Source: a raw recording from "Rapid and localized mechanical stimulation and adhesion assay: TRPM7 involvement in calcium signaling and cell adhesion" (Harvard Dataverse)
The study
The authors built a device that vibrates a soft gel beside a cell and imaged calcium in human umbilical vein endothelial cells (HUVECs). One series varies gel coating, to vary adhesion; another compares TRPM7 siRNA with non-targeting siRNA.

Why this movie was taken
It is one of many recordings in the coating series, not selected for what it shows. The 20 kPa polyacrylamide gel had no crosslinker or fibronectin; no siRNA (condition read from the file name). Left: DIC. Right: same field, YPet/ECFP ratio of the Cameleon calcium sensor (higher = more calcium), log colour scale: blue 1.5 or less, cyan 2.0, green 2.7, yellow 3.7, red 5 or more. Brightness follows sensor fluorescence; colour in dim areas is unreliable. Widefield, 40x, 37 C, roughly 0.4 µm per pixel (inferred). The 20 frames are unevenly spaced: 0-150 s every 30 s (frames 1-6), then 229, 235, 245-305 every 10 s, and 335-455 every 30 s. The stimulus fell in the 150-229 s gap: a glass probe was set about 6 µm from the cell edge, vibrated briefly (about 207 Hz) and lifted. The vibration is not filmed and the probe's position is not logged. Fluorescence was smoothed and background-subtracted, without bleach or drift correction.

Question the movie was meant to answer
Does the calcium ratio differ before and after the stimulus in a cell on uncoated gel, and if so where, by how much and for how long?

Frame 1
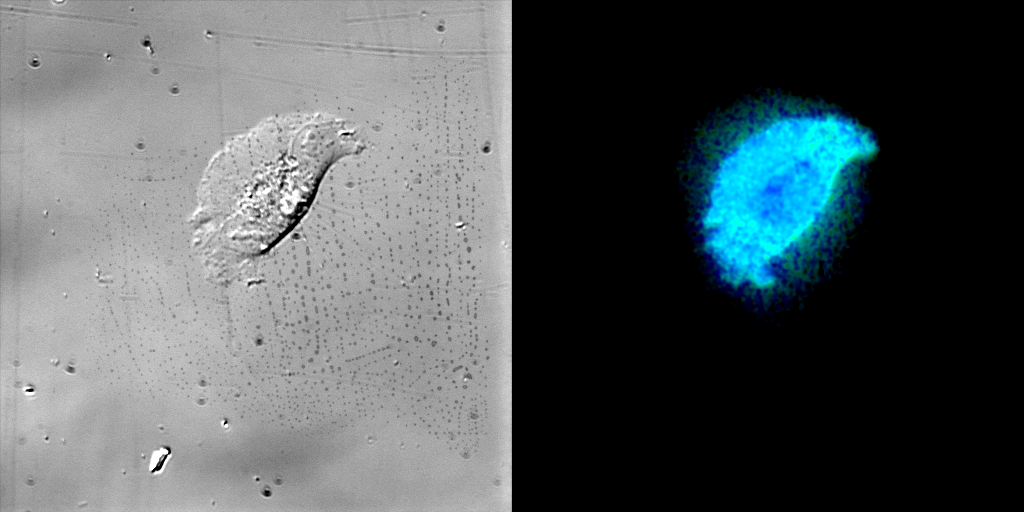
This is a single human endothelial cell, a type that lines blood vessels and senses force through integrin adhesions, the actomyosin cytoskeleton and its membrane. At rest, pumps keep cytosolic calcium near 100 nM by moving it out of the cell and into the ER. Stretch can let calcium in through channels such as TRPM7 or Piezo1, and IP3 receptors can then release ER stores; in HUVECs on fibronectin-coated gels, vibration works through both steps (PMC3203865). In the Cameleon sensor, calcium-bound calmodulin folds onto its target peptide, which increases energy transfer from ECFP to YPet and raises the ratio. The experiment will ask whether shaking the gel triggers this when no fibronectin links the cell to it.

The cell has nevertheless spread, with a broad, thin, rounded margin on one side, a granule-rich centre and a smooth concave edge opposite, drawn between two ends. Such arcs usually mark contractile actin strung between adhesions, and thin straight fibres run from this rim onto the gel, probably retraction fibres, so the rim looks like the rear of a polarised cell that grips through matrix it secreted or adsorbed serum protein. Calcium looks low and nearly uniform, with a ratio near 1.9, which fits rest. The granule-rich centre reads slightly lower (about 1.8), probably because of organelles or thickness. A smooth oval beside it, toward the narrow end, holds a rounded nucleolus-like body and reads slightly higher (about 2.0); this is the likelier nucleus. The speckled halo beyond the DIC outline is dim out-of-focus light, not cytoplasm. One frame cannot show whether this baseline is steady.

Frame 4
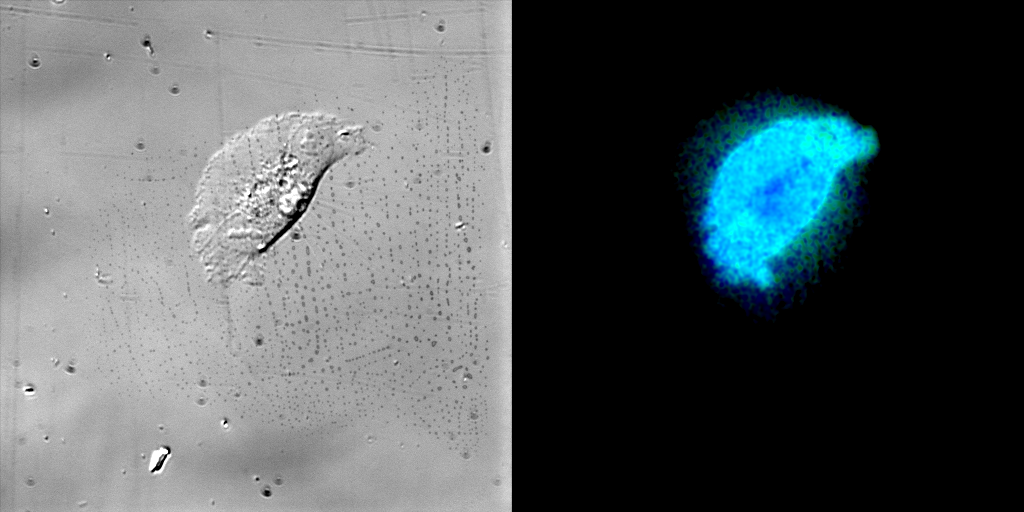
The cell is holding its resting calcium steady: across four samples, ending with the fourth frame (90 s on the stated schedule), the mean ratio stays between 1.91 and 1.92, with no spike or wave. Leak into the cytosol is probably being balanced by the plasma-membrane and ER pumps, although 30 s sampling could miss a brief transient. The lower reading in the granular centre and the higher one over the probable nucleus both persist, so they are stable features rather than flicker.

The edges are more active. The narrow end has pushed out slightly into a broader, blunter tip, and the broad margin has lost some of its notches, which suggests small actin-driven protrusions and ruffles. The tip reads marginally higher, but it is thin and dim, so I would not call this a local calcium rise. The concave rim is drawing in: it has retracted about 0.9 µm toward the cell body in 90 s, while its fine fibres stay behind on the gel. That fits a contractile rear being pulled forward between two anchored ends, so the cell was already moving before any stimulus. This is the quiet baseline for later comparison.

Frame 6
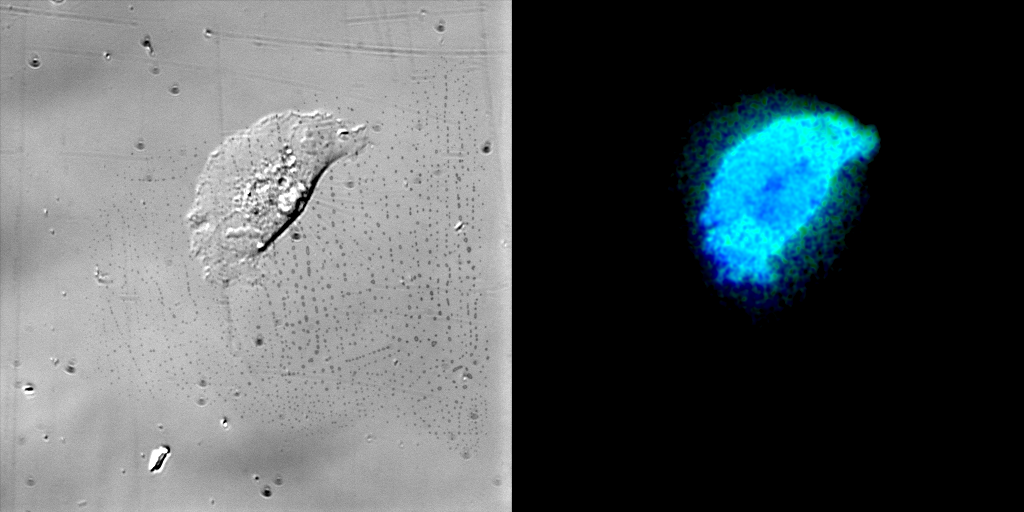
The cell is still at resting calcium in the sixth frame (150 s on the stated schedule), the last before the stimulus gap. The ratio over most of the body stays near 1.9, so calcium leak and pumping still appear balanced, with no wave or global rise.

The last frame does look more uneven: the upper rim near the narrow end reads slightly higher, while the outer fringe of the opposite end reads lower. Calcium could differ locally, but paired high and low edges on opposite sides are also what a small offset between the YPet and ECFP images would produce, and the interior barely changes, so I would not call this signalling. It is a reason to judge any response from the cell interior.

The narrow end keeps ruffling without advancing steadily, so its earlier broadening was probably short-lived. The concave rim continues to retract, now about 1.4 µm from its starting line, or roughly 0.5 µm per minute, and the broad margin opposite has begun to edge outward by about half that. The cell is therefore creeping away from its concave side, with tension at the rear and protrusion at the front.

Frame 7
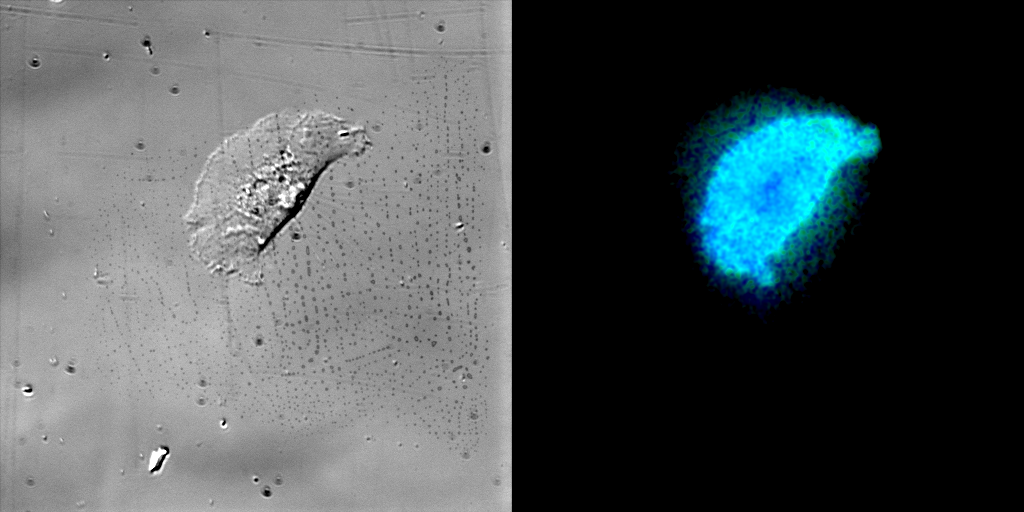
The cell sits at near-resting calcium in this seventh frame (229 s on the stated schedule), the first after the vibration. The ratio is still around 1.9 across the body, the centre is still slightly lower, and no raised zone spreads in from an edge. The simplest reading is that the stimulus opened few channels, as might be expected if weak adhesion passed little strain to the membrane. A rise that came and went in the unfilmed gap is possible but would have to be very short: imaging resumed right after the probe lifted, and another uncoated cell from this dish still showed a strong local rise at its first post-stimulus image, while two fully coated cells were raised throughout and took about a minute to recover.

The earlier high-and-low edge pairing has largely gone, which fits an image offset better than lasting signalling.

The cell stayed attached, but it moved across the gap. Its concave rim drew in a further 1.2 µm in 79 s, nearly twice the earlier average speed, and straightened, while the broad margin advanced by a little under 1 µm. The vibration may have loosened or contracted the rear, or ordinary migration may have quickened; with the gap unfilmed I cannot tell. The narrow end is blunt again and the opposite end has a small ruffled lobe, probably actin-driven, much as the ends ruffled before the stimulus.

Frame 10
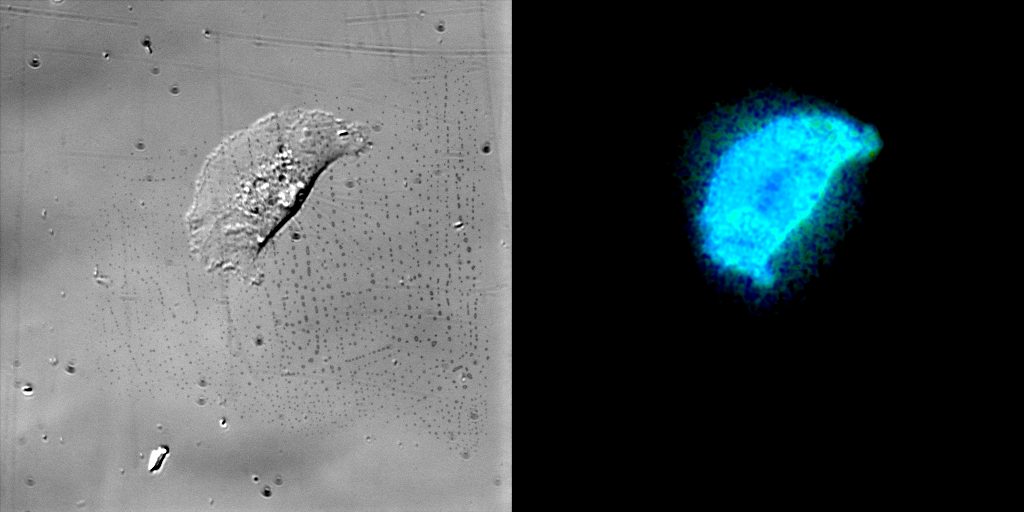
The cell shows a small, brief calcium-sensor rise beside its concave rim. At 235 s the ratio is at rest, but at 245 s it climbs about 9% along the rim, to just under 2.1, and about 6% some 6 µm inside it, with a 2 to 4% lift reaching past the granular centre. By the tenth frame (255 s) it has mostly subsided. In the same region the pre-stimulus samples differed by only a percent or two, so this is larger than the earlier fluctuation. A modest entry at the tense rear edge, or a small store release, followed by pumping would look like this. The opposite margin dips about 5% in the same image, so an offset between the two channels probably exaggerates the edge; it explains the interior lift less well, since the offset-like frame at 150 s left the interior flat.

Coming at least 16 s after the vibration and absent at 229 and 235 s, the rise cannot be assigned to it. It is also far smaller than the global rises seen in coated cells, and below the 10% limit that earlier work with this device used to call a cell responsive (PMC3203865).

The rim itself has nearly paused, drawing in only about 0.2 µm since 229 s. The narrow end tapers again while small ruffles shift at the opposite end, probably ordinary actin turnover, as before the stimulus.

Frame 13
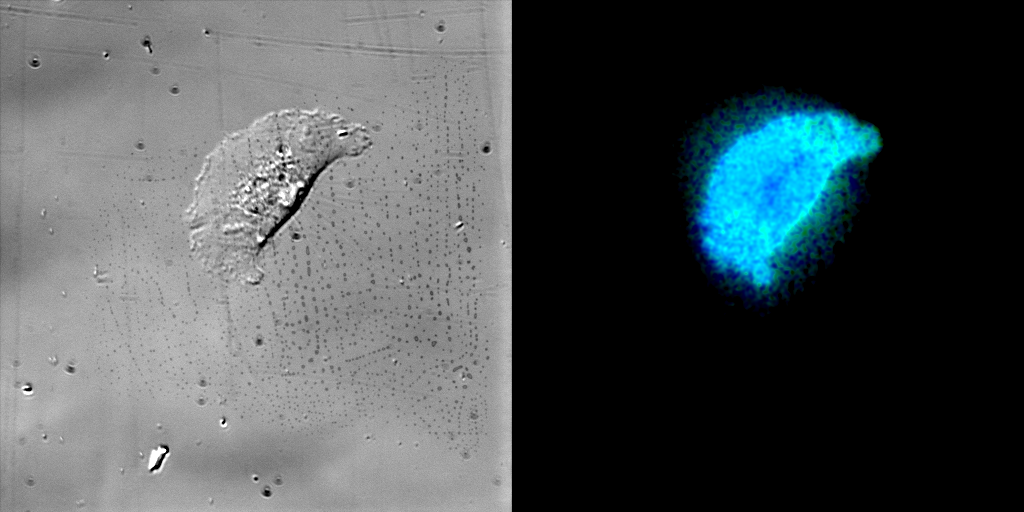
The cell is back at resting calcium through the thirteenth frame (285 s on the stated schedule), now 56 s after the first post-stimulus image. The ratio stays near 1.9 at each 10 s step, and the lift beside the concave rim has died away to within about 3% of baseline, with no wave or gradual climb. Pumping therefore seems to have restored the balance with entry and leak within about 20 s of the small rise, and a large late store release looks increasingly unlikely.

The lower reading stays over the granule-rich centre, and the region of the probable nucleus toward the narrow end still reads slightly higher. Both have kept their place since the start, which supports fixed properties of those regions, such as organelle content or sensor environment, over signalling. Patches elsewhere near the edges change place between samples and are probably noise in thin cytoplasm.

The narrow end has become rounder and blunter again, and the small lobe at the opposite end is slightly more distinct, probably through continued local actin turnover. The concave rim moves by only about 0.1 µm in these samples, so rear retraction has slowed well below its pre-stimulus pace while the ends stay anchored.

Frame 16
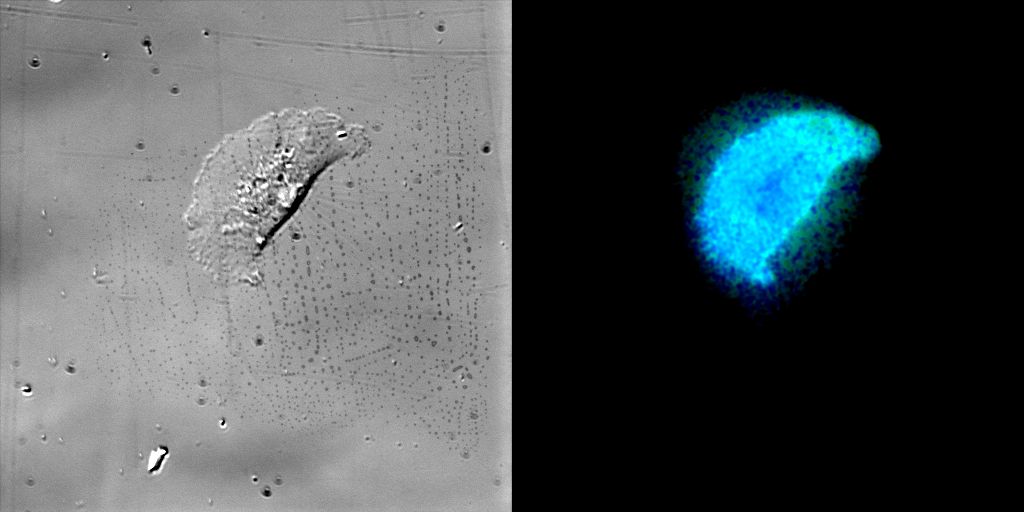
The cell is at resting calcium in the sixteenth frame (335 s on the stated schedule), 106 s after the first post-stimulus image, with no wave or sustained climb, so pumping still appears to match entry and leak. Within the interval the zone beside the concave rim lifted again: at 305 s it read about 4% above baseline and it was close to rest by 335 s. This is smaller than the lift at 245 s but lies in the same place, which hints at a recurrent weak fluctuation at the rear edge rather than a response with a clear start. The region of the probable nucleus keeps its slightly higher reading and does not spread.

At the 295 s sample, the outermost upper rim and narrow tip read high while the opposite fringe read low, and this faded by the next sample. Its return and quick loss, like the pre-stimulus episode, favour image offset over signalling.

The streak-like folds near the opposite end have softened and its small lobe keeps a short ruffle, probably as folds flatten and are resorbed through actin turnover. The narrow end has broadened again. The concave rim creeps inward by about 0.2 µm between its anchored ends, and the broad margin edges outward, so the cell shows no sign of losing tension or attachment.

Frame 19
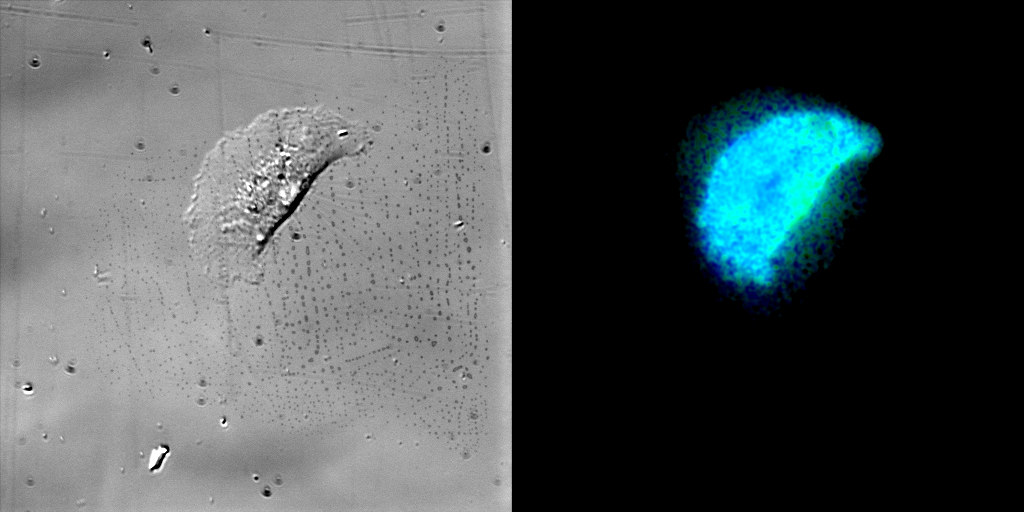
The cell is near resting calcium at 365 and 395 s, but the nineteenth frame (425 s on the stated schedule) brings the largest small rise of the recording, along the middle of the concave rim. The ratio there reaches about 2.1, roughly 10% above baseline; it is about 8% up some 6 µm inside and 4% up as far as 20 µm in, including the granular centre. The opposite margin does not drop appreciably, and earlier offset-like frames left the interior flat, so image offset explains this less well than the edge pairings. A small local entry or store release at the tense rear is therefore plausible, although one sample cannot establish it. Similar, weaker lifts came and went in the same zone at 245 and 305 s. Coming 196 s after the first post-stimulus image, this one is hard to tie to the vibration; repeated weak fluctuation in a retracting rear edge is at least as likely.

The centre remains lower than its surroundings. The ruffled folds on the broad margin near the opposite end have faded, probably as protrusions flattened, while the narrow end briefly sharpened. The concave rim has drawn in about another 0.5 µm since 335 s, a slow continued retraction without detachment, and no sudden contraction marks the moment of the rise.

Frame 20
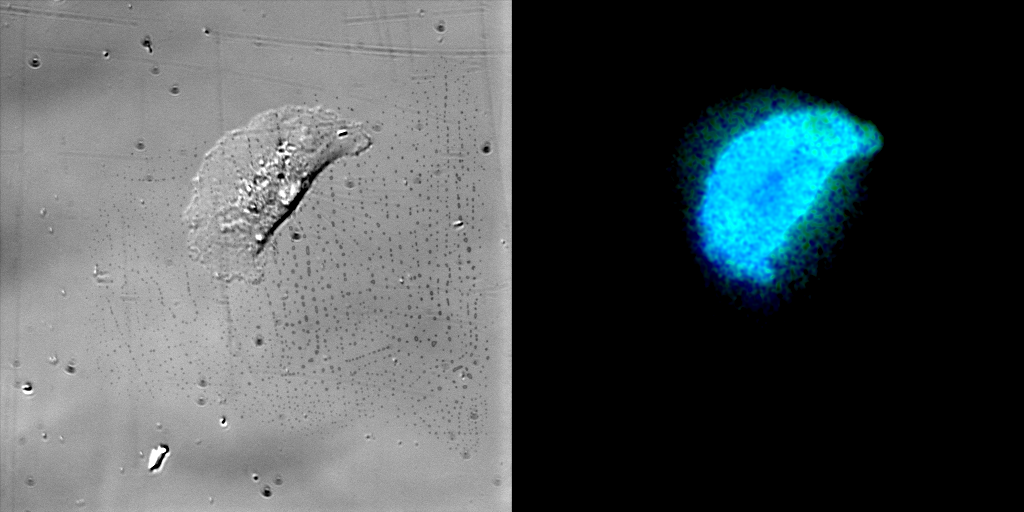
The cell ends the recording close to resting calcium. In the twentieth frame (455 s), the rise beside the concave rim has mostly gone, though that zone still reads about 3% above baseline. A small local calcium rise pumped down within 30 s would look like this. It exceeds the pre-stimulus variation there, but with its late timing and single-sample peak I would not count it as a response to the vibration. The region of the probable nucleus still reads slightly higher without spreading, and the granular centre stays lower.

The narrow end has rounded into a blunt tip, and the margin of the opposite end is more clearly outlined, probably through the same actin turnover seen before the vibration. Over the whole recording the concave rim has drawn in about 3.6 µm and much of the broad margin has advanced about 2 µm, with nearly constant spread area: the cell has crept away from its concave side while keeping both ends attached.

From 229 s onward, then, this cell shows no large or sustained calcium difference from its baseline, only weak, brief lifts beside the rear. Weak coupling to the uncoated gel could explain that, but one cell cannot show it, and another uncoated cell in the same dish did respond. A response confined to the unfilmed gap would have had to end almost as soon as the probe lifted.

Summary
A resting endothelial cell balances calcium leak against pumping out of the cytosol and into the ER. Cameleon reports the balance; stretch can tip it by opening channels, if adhesions or membrane carry the strain. Despite the uncoated gel, this cell was already spread and polarised, with a broad rounded margin and a concave rim that probably holds contractile tension between two anchored ends.

The mean ratio stayed near 1.92 from 0 to 150 s, lower over the granular centre. At 229 s, after the unfilmed vibration, it was still at rest, and no large or sustained rise followed through 455 s. Beside the concave rim the ratio lifted briefly at 245 s (about 6 to 9%), 305 s (about 4%) and 425 s (about 8 to 10%), mostly subsiding by the next sample. High-and-low edge pairs at 150 and 295 s probably reflect channel offset.

The cell crept away from its concave side throughout: the rim drew in about 3.6 µm (1.4 before, 1.2 across the gap, 1.1 after) and much of the broad margin advanced about 2 µm, while area changed little. The narrow end repeatedly blunted and tapered.

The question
The movie answers this partly. Frames 1–6 (0–150 s) give a baseline near 1.92, and frames 7–20 (229–455 s) average within about 1% of it. The only differences are brief lifts within roughly 6 to 20 µm of the concave rim in frames 9, 15 and 19. They exceed the 1 to 2% local pre-stimulus variation but peak at or below about 10%, the limit under which earlier work with this device scored a cell as non-responsive (PMC3203865). They start at least 16 s after the vibration and recur, so they cannot be assigned to it; six baseline samples 30 s apart may simply have missed such events.

A large response hidden in the gap is unlikely. In two fibronectin-coated cells of the dataset the whole cell was at or near the top of the scale at the first post-stimulus image and needed about a minute to recover, and another uncoated cell from this dish was still locally high then, recovering in about 15 s. Only a shorter transient would be missed here. Those cells show that the sensor type can report large rises, though this cell had no maximal-calcium control. Because the same-dish uncoated cell did respond, missing coating alone does not account for the silence.

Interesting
1. The cell migrates with the concave rim as its rear. Retraction ran at about 0.5 µm per minute before the stimulus, 0.9 across the gap and 0.3 afterwards, and fine fibres radiate from the rim onto the gel, probably retraction fibres. The motion is clear (high confidence); whether vibration caused the faster step is unknown. Unstimulated and sham-probe cells filmed without a gap would test this. The rows of dots across the field are not cell remnants: the same pattern appears in other dishes, so it belongs to the optics.

2. The granule-rich centre reads lower throughout, while a smooth oval toward the narrow end, with a nucleolus-like body, reads slightly higher and is probably the nucleus (moderate confidence). Both are stable, so they may reflect organelles, thickness or sensor environment rather than calcium. A nuclear stain, confocal imaging and ionophore/EGTA calibration would separate these.

3. The brief lifts recur beside the retracting rim, where tension is probably highest. They could be small stretch-gated entries during migration, but channel offset or other imaging error may contribute (low confidence). Faster simultaneous two-channel imaging of unstimulated cells, with a channel blocker and traction imaging, would test this. Paxillin staining and integrin blocking would show how the cell grips an uncoated gel.

